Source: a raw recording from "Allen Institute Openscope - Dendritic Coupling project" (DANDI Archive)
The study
Awake, head-fixed mice, free to run on a wheel, were habituated to Gabor-patch sequences and natural movies whose patterns were violated in later sessions. A dual-beam two-photon mesoscope recorded two depths at once, to ask whether coupling between apical dendrites and cell bodies depends on how well visual input matches predictions.

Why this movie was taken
It is one excerpt of many recordings, not chosen for what it shows, and may be uneventful. Male mouse 634402 (Cux2-CreERT2;Camk2a-tTA;Ai93, 141 days), anteromedial visual area. Layer 2/3 pyramidal neurons express GCaMP6f, brighter when calcium rises with activity. Left: nominal 50 µm, aimed at apical dendrites (may include upper somata). Right: 175 µm, aimed at cell bodies. A bright cell can ghost at the same spot in the other panel. Gabor sequences ('rotate' block) run throughout: four 0.3 s images then 0.3 s blank, every 1.5 s. Surprise sequences: 7.9-10.6, 22.9-25.6 and 45.4-49.6 s. Mean running speed is 0 throughout. The clip lasts 50.17 s (160 frames, each averaging 3 raw frames at 9.5 Hz, about 0.32 s), so single images are barely resolved. Motion-corrected and denoised by the authors; fixed contrast set separately per panel, gamma 0.7; scale not recorded; view may be rotated or mirrored.

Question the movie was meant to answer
Does activity in either plane change during regular or surprise sequences, and how do the two planes compare?

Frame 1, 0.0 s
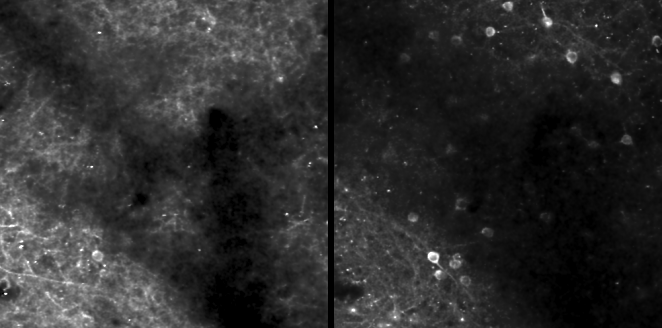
Layer 2/3 pyramidal neurons of this higher visual area receive input in two compartments. Their basal dendrites and somata collect mostly local and feedforward input, while their apical tufts in layer 1 are known from other work to receive feedback from other cortical areas and higher-order thalamus. Predictive-processing models propose that comparing these streams signals a mismatch, so the experiment asks whether tuft and soma activity couple differently when a learned Gabor sequence is violated.

GCaMP6f reports calcium entering during spikes, and in dendrites also during local synaptic or regenerative events. The shallow plane holds a dense felt of fine processes with a few longer dendrites, as expected near layer 1. The deeper plane holds scattered somata, many ring-shaped because the sensor is excluded from the nucleus, and one sends out a thick process, probably its apical dendrite. The round "soma" in the shallow plane matches the position of the brightest deep cell, so it is probably that cell's ghost. Dark bands shared by both depths are probably shadows of surface vessels, leaving neurons beneath them poorly sampled.

The mouse is stationary and regular sequences are running. A few somata are bright, but one frame cannot separate firing from high sensor expression, so this serves as the baseline.

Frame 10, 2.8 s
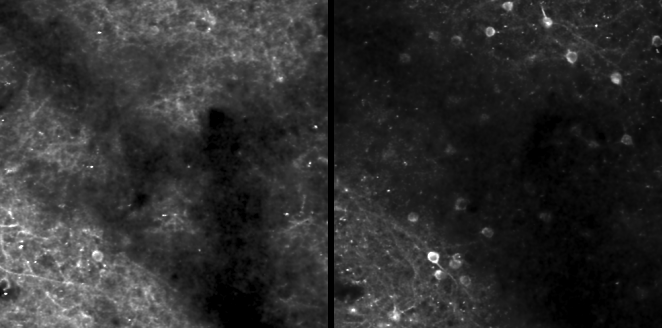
One small structure among the deep-plane processes, near the edge of the field and below the brightest soma, produces a brief calcium transient. It is dim through 1.9 s, flares at 2.5 s together with short processes radiating from it, and has partly faded by 2.8 s. A rise within about half a second and a fall this quick fit GCaMP6f reporting a short spike burst or a local dendritic event. The radiating shape suggests a soma just out of focus with its proximal dendrites, or a dendritic branch point, but I cannot tell which.

Most other somata hold steady, including the brightest, whose glow therefore still cannot be read as firing; one faint ring-shaped soma far across the deep field rises slightly at 0.6 s and recovers. The shallow plane shows no flare at the active structure's position. A short process at its lateral edge does brighten in the same frame, 2.5 s, but far away, so it is no evidence of tuft involvement by this cell. At 2.8 s fine texture and some cell outlines alter in both planes at once, probably slight axial brain movement rather than activity. Only regular sequences have run, and one event cannot be tied to a Gabor image.

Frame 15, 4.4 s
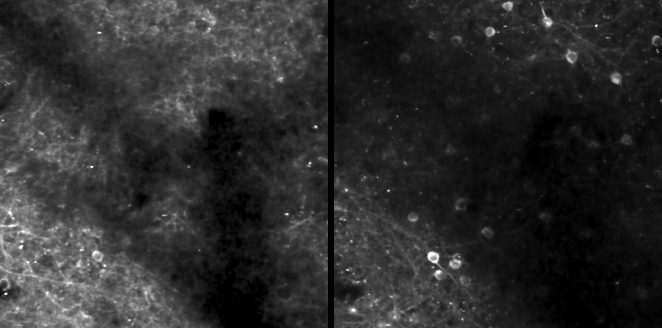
The deep-plane structure that flared at 2.5 s is returning to rest, as its calcium is presumably pumped out and buffered and GCaMP6f unbinds. Its centre and radiating processes fade together: most of the signal is gone by 3.2 s, and a small tail reaches background by 4.1-4.4 s, with no second flare. A fast rise followed by a fall and tail, confined to one structure, supports a real calcium transient over brain movement, which would have altered neighbouring structures too. It cannot separate a spike burst from a local dendritic event.

Beside the brightest soma, one ring-shaped neighbour brightens abruptly at 4.4 s after resting through 4.1 s, while the brightest cell and the other somata hold steady. This may be the start of a small somatic transient, but it needs later frames to confirm.

In the shallow plane, a short process beside the vessel shadow brightens at 3.2-3.5 s and is back to rest by 3.8 s, with no deep flare at its position, so it is probably a small local dendritic event. The other shallow processes keep the same pattern, so regular sequences are not visibly driving a shared tuft response, although weak signals could be missed.

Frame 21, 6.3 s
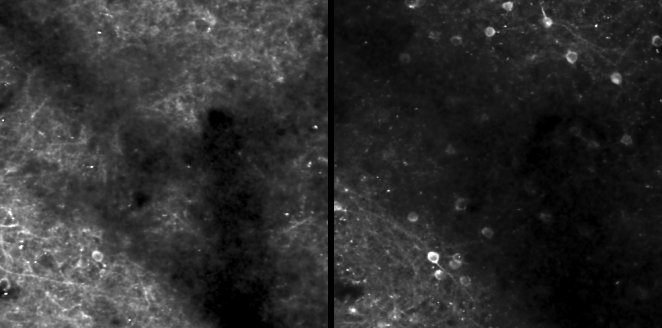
Two structures cut off by the edges of the deep field start calcium transients just before 6.3 s, during regular sequences. A ring-shaped soma at one edge and a small structure at the lateral edge each gain about half of their resting raw signal by 6.3 s, while neighbouring somata keep theirs. Changes this large, confined to single structures, fit spike bursts or regenerative events better than brain movement, although both lie where the view is cut and their shape cannot be judged.

Earlier in the interval, the ring-shaped neuron beside the brightest soma has finished a small transient, which confirms the rise at 4.4 s. Its GCaMP6f signal has halved by 4.7 s and is back near rest by 5.0 s, where it stays, while its neighbours remain steady. A change confined to one soma fits a brief spike burst in that cell, followed by calcium clearance. It suggests sparse firing, which is usual for layer 2/3, but one event gives no link to a particular Gabor image.

The shallow processes show no clear transient matching that soma in place, so it has no visible tuft counterpart.

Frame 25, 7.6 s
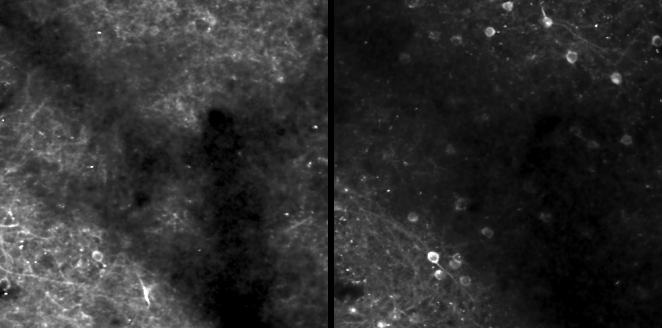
A dendrite in the shallow plane produces the strongest apical-level calcium transient so far. A tapering process near the field's edge is only faintly raised at 6.9 s, brightens sharply at 7.3 s and is brighter still at 7.6 s along a visible stretch, while neighbouring processes barely change. No deep structure at the same spot matches it, which argues against a ghost. It could be spikes backpropagating from a soma outside the plane or a local dendritic spike; without its parent soma I cannot separate these. It begins before the 7.9 s surprise onset, so the violation did not trigger it.

It follows a run of events at both depths. In the deep plane, the ring-shaped soma cut by the field's edge roughly doubles its raw signal by 6.6 s and then falls steeply, which confirms a real spike burst, while the lateral-edge structure is already dimming. In the shallow plane two short processes flare at 6.6 s, away from either deep source. A deep structure at the bottom edge flares at 6.9-7.3 s and is fading by 7.6 s; a matching shallow spot is probably its ghost. Most other somata stay steady, so this is a cluster of separate events rather than a population response.

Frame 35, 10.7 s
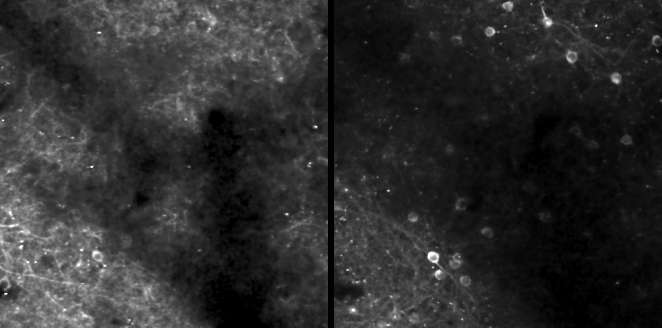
The shallow dendrite that fired just before the surprise is recovering, presumably as calcium is pumped out and buffered and GCaMP6f unbinds. Its signal drops steeply between 7.6 and 8.2 s, then fades slowly to a faint forked process by about 9.2 s. It does not flare again in these frames, so the violated sequences did not visibly re-excite this branch. The deep structure at the bottom edge also fades by 8.2 s, completing its own transient.

Almost the whole first surprise block (7.9-10.6 s) falls in this interval, yet neither plane shows a shared response. The main somata keep their brightness, and the shallow neuropil does not rise together. One thin shallow process near the far upper corner looks clearer from 9.8 s, but a small focus shift could also explain it. Mismatch responses, if present, may be sparse, subthreshold or too weak to see without trial averaging, so one block cannot rule them out.

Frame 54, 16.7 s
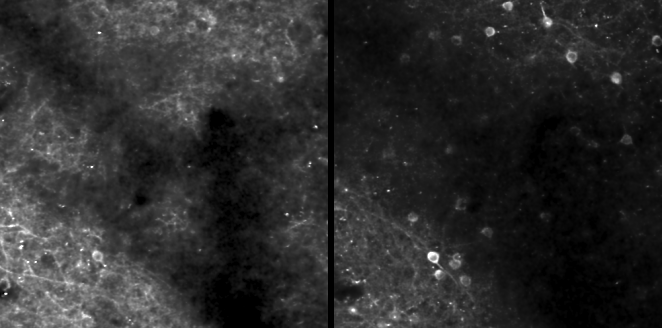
Regular sequences have resumed, and at 12.0-12.3 s cells and dendrites at both depths fire together, about a second and a half after the surprise block ended. In the deep plane, the ring-shaped soma farthest along the cluster beside the brightest cell nearly doubles its raw signal. The pyramidal neuron with the thick, probably apical, process brightens too, along with that process and, faintly, another dendrite. In the shallow plane, the thin upper-corner dendrite flares along its length and several short processes further along the same side brighten. Most signals collapse by 12.6 s, while the pyramidal soma keeps a tail for about three seconds, as calcium clearance would leave. Both deep somata have dim shallow ghosts, but the dendrite has no deep match at its position and so is real. A soma cut by the deep field's lateral edge, on the dendrite's side, also rises at 12.3 s. Shared input or arousal, chance, or a delayed effect of the block could each explain the timing; a violation in the current sequence is not needed.

Otherwise the network is quiet. A faint round cell body beside the ghosted shallow soma fades gradually until about 14 s, and the upper-corner dendrite was slowly gaining clarity before it fired, so slow depth drift probably adds to the picture.

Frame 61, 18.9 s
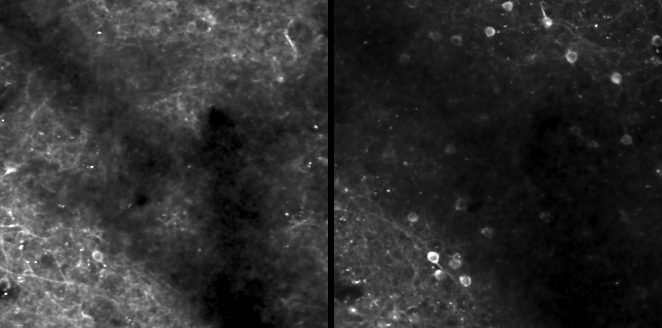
Several structures start calcium transients almost together at 18.9 s, during regular sequences, so violation is not needed for activity in either plane. In the shallow plane, the thin upper-corner dendrite brightens along its length and a short process at the opposite edge flares. In the deep plane, the ring-shaped soma farthest along the cluster beside the brightest cell rises sharply, and the soma cut by the lateral edge on the dendrite's side begins to rise. All were near baseline at 18.6 s. The dendrite and the ring-shaped soma also fired together at 12.0 s, and the edge-cut soma rose with them, so the pairing is starting to repeat. They lie far apart, and neither shallow process has a deep match, so they are not ghosts. Shared drive to separate cells could explain it; the edge-cut soma could instead be the dendrite's parent cell, but two events cannot show this.

Earlier, a small deep structure beside the dark gap near the field's edge flares at 17.0-17.4 s and declines slowly. A weaker spot at the same place in the shallow plane follows it, probably as a ghost. The ring-shaped neuron next to the brightest soma fires a second brief transient at 18.0 s and is near rest by 18.6 s, again with its neighbours steady.

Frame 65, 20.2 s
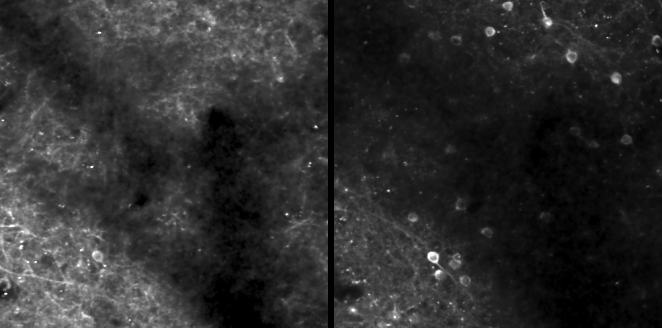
The calcium transients that began at 18.9 s end within about a second, but not all in step. The shallow upper-corner dendrite holds its level at 19.2 s and then falls almost to baseline by 19.6 s. The deep ring-shaped soma has already lost more than half of its signal by 19.2 s. The short process at the opposite shallow edge is weaker at 19.2 s and nearly gone by 19.6 s.

The soma cut by the deep field's lateral edge peaks later, at 19.2 s, where its raw signal is up by about three quarters; it is still clearly raised at 19.6 s and recovers by 20.2 s. Its rise begins in the same frame as the dendrite's, as it would if spikes in that soma also invaded its tuft, yet it outlasts the dendrite. A larger calcium load in a soma could explain this, as could two separate cells with a common drive, so it is only a candidate pair.

Such brief signals fit short spike bursts or local dendritic events, followed by calcium clearance and GCaMP6f unbinding. Nearby processes and the ghosted soma barely change, so movement is an unlikely cause. None of these structures fires again by 20.2 s although regular sequences continue, so they are not responding strongly to every 1.5 s cycle.

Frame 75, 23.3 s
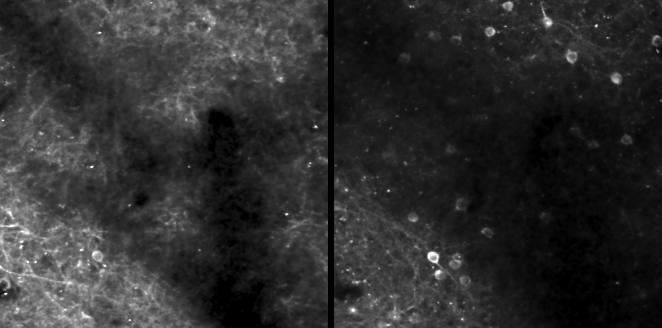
The network has mostly settled to its resting state just as the second surprise block begins. The shallow upper-corner dendrite finishes recovering: a faint trace persists at 20.2-20.8 s and weakens over the next two seconds. This slow tail after the sharp fall fits residual calcium clearance and GCaMP6f unbinding, though slight depth drift could also hide so thin a process. In the deep plane, the ring-shaped soma and the edge-cut soma that fired at about 19 s stay low, and the brightest cell holds steady.

One small change appears at 23.3 s: the ring-shaped soma that fired strongly at 6.6 s, cut by another edge of the deep field, begins to brighten. The current moment is only about 0.4 s after the 22.9 s block onset. In an earlier OpenScope study with these Gabor sequences, the violation was a replaced fourth image [PMC10860604]. If that holds here, the unexpected image would not appear until about 23.8 s, so this soma's rise precedes it and the moment is otherwise a quiet pre-violation baseline.

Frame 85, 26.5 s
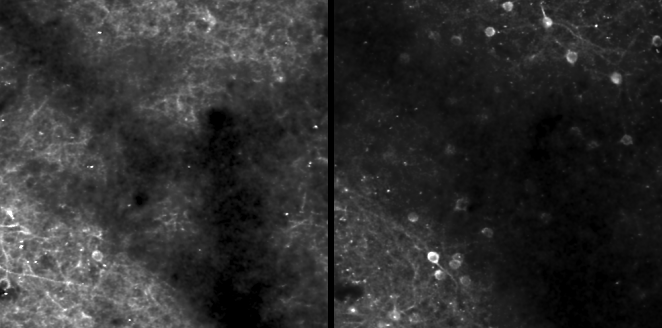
A deep-plane structure near the bottom edge produces the strongest transient of this interval: its GCaMP6f signal is up at 25.6 s, peaks at 25.9 s with short radiating processes, and is largely down by 26.5 s. The same structure, with the same outline, flared at 2.5 s, so this is a second and stronger burst or regenerative event. A coincident shallow spot at the same position is probably its ghost.

One point on the long shallow dendrite also brightens at 25.6-25.9 s and fades. No deep structure matches it, so it is probably a real, local dendritic event. The small structure beside the dark gap flares again at 24.0-24.3 s; its signal is stronger in the deep plane, so the shallow spot there is probably a ghost. The edge-cut ring-shaped soma peaks at 23.7 s. At 26.5 s two short shallow processes brighten.

If the violation is the fourth image, at about 23.8 and 25.3 s, the soma's peak is too early to be a response, and the others follow within about half a second. But different sites respond each time, and both deep structures also fired during regular sequences, so coincidence remains possible. Most somata and the neuropil hold steady, with no population-wide mismatch response or demonstrated tuft-soma coupling.

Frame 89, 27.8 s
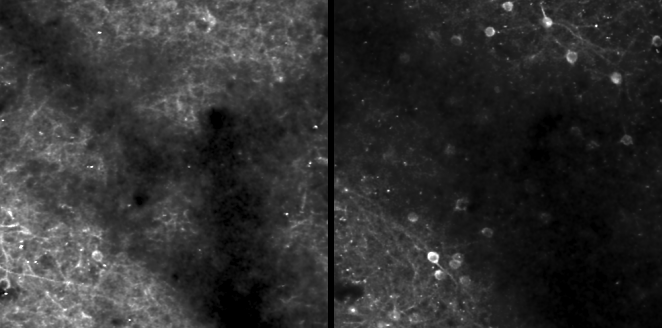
The deep structure near the bottom edge returns to rest after the second surprise block, with regular sequences running again since 25.6 s. Its centre and short processes are still faintly raised at 26.5 s and weaken further by about 27.1 s, as expected while calcium is cleared and GCaMP6f unbinds.

In the shallow plane, a short process at the field's edge is also recovering. It is brightest at 26.5 s, is about halved at 26.8 s and then fades slowly to 27.8 s, while adjacent processes and the ghosted soma hold steady. No deep structure at the same spot matches it, so a ghost is unlikely, but its parent soma cannot be identified.

The shallow plane then becomes slightly busier. One spot brightens at 27.4 s and two short processes at 27.8 s, each with no deep flare at its place, and the neuropil as a whole rises faintly, by about 1% of raw intensity, while the vessel shadow does not. Many small dendritic events would do this, though slight axial movement could contribute. No deep soma fires. The change comes about two seconds after the block and is small, so I cannot call it a rebound.

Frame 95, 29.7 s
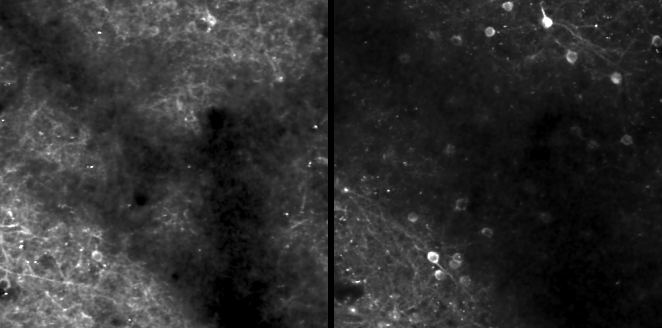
A deep-plane pyramidal neuron fires what is probably a strong spike burst during regular sequences, the clearest soma-dendrite event so far. It is the cell with the thick, probably apical, process, which fired more weakly at 12.0 s. It rests through 28.7 s, then its GCaMP6f signal jumps at 29.0 s, stays high at 29.3 s and is falling by 29.7 s. The thick process and the dendrites running from the soma brighten in the same frame, as expected if spikes back-propagate into them, though 0.32 s sampling cannot show whether soma or dendrite led.

A shallow structure at the same position flares and fades in step and is probably largely this cell's ghost. The shallow neuropil around it also brightens faintly at 29.0-29.3 s, by about 2% of raw intensity, and a spot beside the ghost does too, beyond what the ghost's outline accounts for. Unresolved tuft branches could produce this, but so could scattered light from so bright a cell, so coupling between the planes is not demonstrated.

Separately, a ring-like structure at the shallow edge peaks at 28.1 s and fades by 28.7 s, with no deep match. At 29.7 s a small structure at the deep field's lateral edge starts to brighten. A single burst cannot be assigned to a particular Gabor image.

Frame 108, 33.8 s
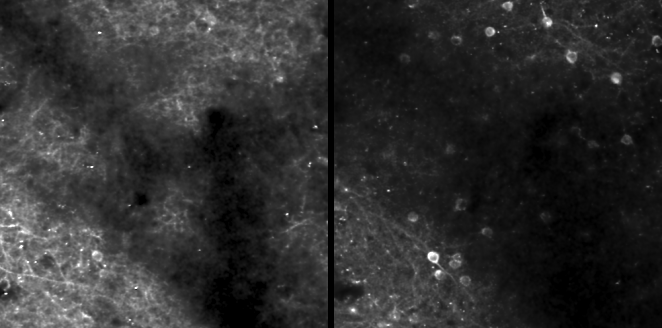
The deep pyramidal neuron that burst at 29.0 s returns to rest. Its soma and the dendrites running from it fade steeply by 30.3 s and then slowly, so that by 33.8 s the cell body is at its resting level and the dendrites blend back into the background. That course fits calcium clearance and GCaMP6f unbinding, with no second burst visible across more than two regular cycles. The thick process stays visible after the soma dims, so some of its brightness is probably resting sensor signal. The shallow structure above it dims in step, as a ghost would.

Other deep cells fire briefly in turn. The small structure at the lateral edge peaks at 30.0 s and is near rest by 30.6 s. A ring-shaped soma at the opposite edge rises at 30.9-31.2 s and recovers by 31.6 s. The structure beside the dark gap flares again at 32.2-32.5 s, its third clear event; the shallow spot that follows it is weaker and at the same place, so it is probably a ghost. By 33.8 s the edge-cut ring-shaped soma that fired at 6.6 s is brightening again. These events follow one another rather than coinciding, which is sparse firing in regular sequences, not a shared response.

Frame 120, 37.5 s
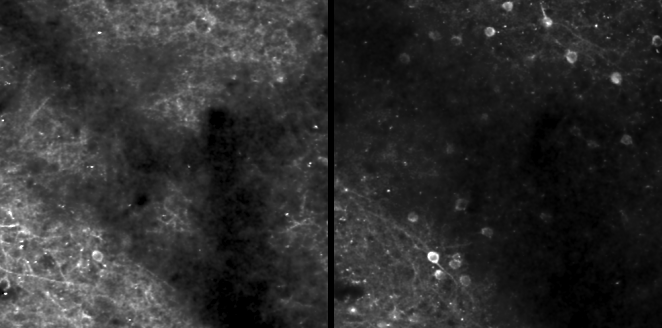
A deep-plane neuron or dendrite at the lateral edge of the field fires a brief calcium transient during regular sequences, its second and larger event after the one at 30.0 s. It is at rest at 35.0 s. By 35.7 s its centre is bright and fine processes running from it toward the brightest soma stand out, and by 36.3 s it has largely dimmed. A rise shared by the centre and its branches fits a short spike burst spreading into dendrites, or a local regenerative event around a branch point; with no clear cell body in view I cannot separate these. A shallow spot at nearly the same position flares in step and is probably its ghost, so this is not evidence of tuft-soma coupling.

Two other deep structures fire. The edge-cut ring-shaped soma rises to about half above its resting raw signal at 34.4 s and recovers by 35.0 s. The structure beside the dark gap flares at 35.0-35.3 s, with a weaker shallow ghost, just before the lateral-edge event. The shallow neuropil shows no shared rise, and the neuron that burst at 29.0 s stays at rest. By 37.5 s some deep dendrites and a soma outline look fainter while a thin straight shallow process sharpens, so a small depth shift is likelier than changed activity.

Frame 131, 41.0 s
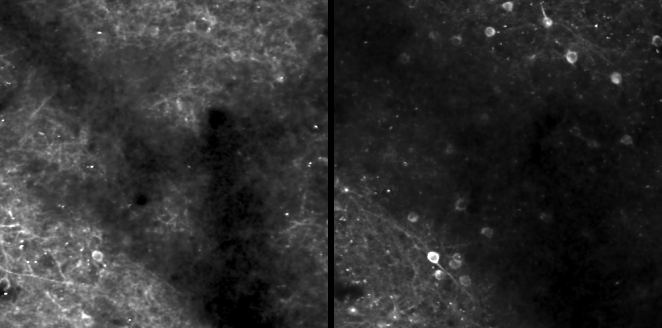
Several deep cells begin small calcium transients at the end of an otherwise quiet interval of regular sequences. The brightest deep soma itself brightens at 40.7-41.0 s: its rim gains signal, its saturated core spreads, and its shallow ghost rises with it. Its saturated centre hides the true size, so earlier steadiness of this cell must be read with caution. A ring-shaped soma in the cluster near the cell that burst at 29.0 s is also starting to rise at 41.0 s, and the small structure at the lateral edge flares for the third time, after 30.0 and 35.7 s. In the shallow plane a short process near the bottom edge brightens at 41.0 s. It shares no position with the deep structures, so it is not a ghost of any. Close timing at scattered sites suggests a shared drive or chance; it does not show coupling.

Before this, a short shallow process beside the vessel shadow flares at 40.1 s and is near rest by 40.7 s. An oblique branch meeting the long shallow dendrite becomes clearer by 38.8-39.1 s and stays so through 41.0 s, without the decay of a transient. A dark gap becomes rounder and two faint deep somata lose contrast over the same seconds, so slow depth drift is likelier there.

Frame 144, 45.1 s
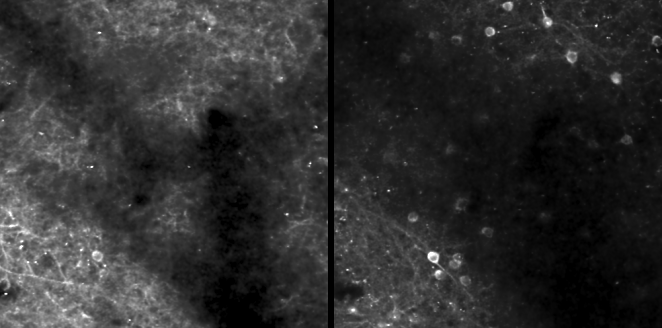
The group of small calcium transients that began near 41.0 s ends, and single dendrites then fire in the shallow plane. The deep structure at the lateral edge and the brightest soma are mostly down by 41.3-41.7 s, while a ring-shaped soma near the cell that burst at 29.0 s peaks at 41.3 s and has fallen by 41.7 s. The short shallow process near the bottom edge dims by 41.7 s and then fades more slowly. Nearby tissue keeps its pattern, so calcium clearance and GCaMP6f unbinding explain this better than movement. Their similar timing at separate sites does not show coupling.

The oblique branch that meets the long shallow dendrite then brightens along its length at 42.0-42.3 s and is back by 42.6 s: a real transient, distinct from its earlier slow gain in clarity. At 43.5-43.9 s another straight process, across the vessel shadow, does the same. Neither has a deep match, so both are probably backpropagated or local dendritic events, during regular sequences.

By 44.5-45.1 s the thin upper-corner dendrite looks clearer while faint round cell bodies near it fade and the dark gap loses contrast, which fits a depth shift better than firing. The third surprise block starts only at 45.4 s, so later changes in thin processes need caution.

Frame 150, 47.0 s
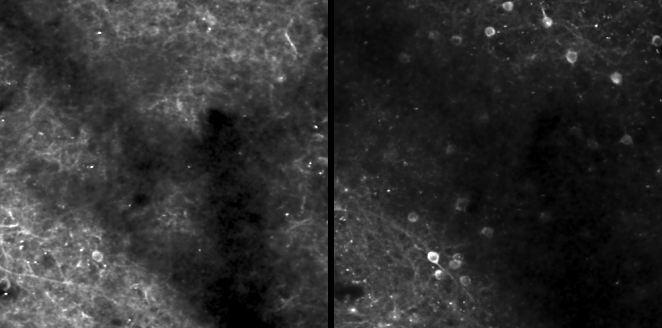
The thin upper-corner dendrite in the shallow plane starts a calcium transient during the third surprise block. It stays near its 45.1 s level through 46.7 s, then brightens sharply along its visible length at 47.0 s. It is not alone. Short shallow processes further along the same side rise at 46.7-47.0 s, and the soma cut by the deep field's lateral edge begins to rise at 47.0 s. That soma also rose with this dendrite at 12.0-12.3 and 18.9 s, so it is now a plausible parent cell, though shared input to two cells would look the same. No deep structure brightens at the dendrite's own position, so a ghost is unlikely. The deep ring-shaped soma that joined in at 12.0 and 18.9 s stays at rest.

Elsewhere a short shallow process peaks at 46.7 s and fades, and the shallow neuropil rises faintly, by 1-2% of raw intensity, while the vessel shadow does not.

If the violation is the fourth image, it came on at about 46.3 s, roughly 0.7 s before this rise, which also falls near the start of the next sequence at 46.9 s. The same dendrite fired twice during regular sequences, so it does not need a violation. The main deep somata hold steady, so no strong population response appears.

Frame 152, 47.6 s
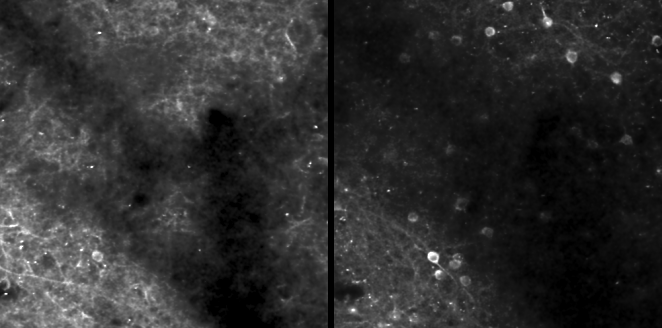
The upper-corner shallow dendrite completes the rise of its calcium transient and begins to recover. Its GCaMP6f signal peaks at 47.3 s, when the bright stretch also reaches further toward its lower end, and by 47.6 s the whole visible length has dimmed but is still raised. A rise over two frames followed by a quick fall confirms a real transient rather than the slow focus shift seen before 45 s. The shared rise and fall along the branch fits backpropagating spikes or a regenerative dendritic event better than input to a single spine.

The soma cut by the deep field's lateral edge peaks in the same frame and is falling by 47.6 s, and short shallow processes on the same side rise and fall with them. This is the third time that soma and dendrite have been active together, and neither has clearly fired without the other. One neuron whose spikes invade its tuft would behave this way. But the relative size of the two signals changed from event to event and no process is seen joining them, so two co-driven cells remain possible.

If violations are fourth images, the next comes at about 47.8 s, so this event peaks and starts to decay before it. Only the 46.3 s violation, or the expected images after it, could have contributed. The main deep somata hold steady.

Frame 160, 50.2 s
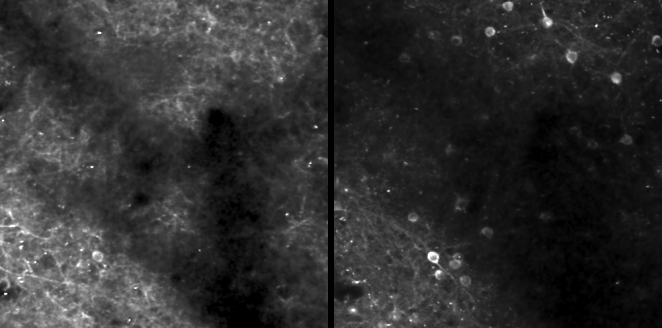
The upper-corner shallow dendrite returns to rest as the third surprise block ends. Its GCaMP6f signal is close to its pre-event level by 48.0 s and fades slowly after that, as calcium clearance and sensor unbinding would produce. Faint round cell bodies nearby are clearer at 50.2 s, so renewed depth drift probably hides some of this tail.

Near the bottom edge, the dendrite that fired at 7.3-7.6 s before the first block fires again: it jumps at 48.6 s, stays raised at 48.9 s and is nearly at rest by 49.8 s. No deep flare shares its position. The deep structure at the lateral edge that flared at 6.3 s also fires, rising at 48.3 s and peaking at 48.6 s. If a violation came at 47.8 s, both follow it within a second; one at 49.3 s would follow no clear new event until the structure beside the dark gap brightens at 50.2 s, after the block. Both structures had also fired during regular sequences.

The main deep somata hold steady. Across the clip, both planes show sparse, brief events in regular and surprise sequences alike, with no strong population mismatch response. One soma-dendrite pair fired together repeatedly but cannot be shown to be one neuron; weak effects would need trial averaging.

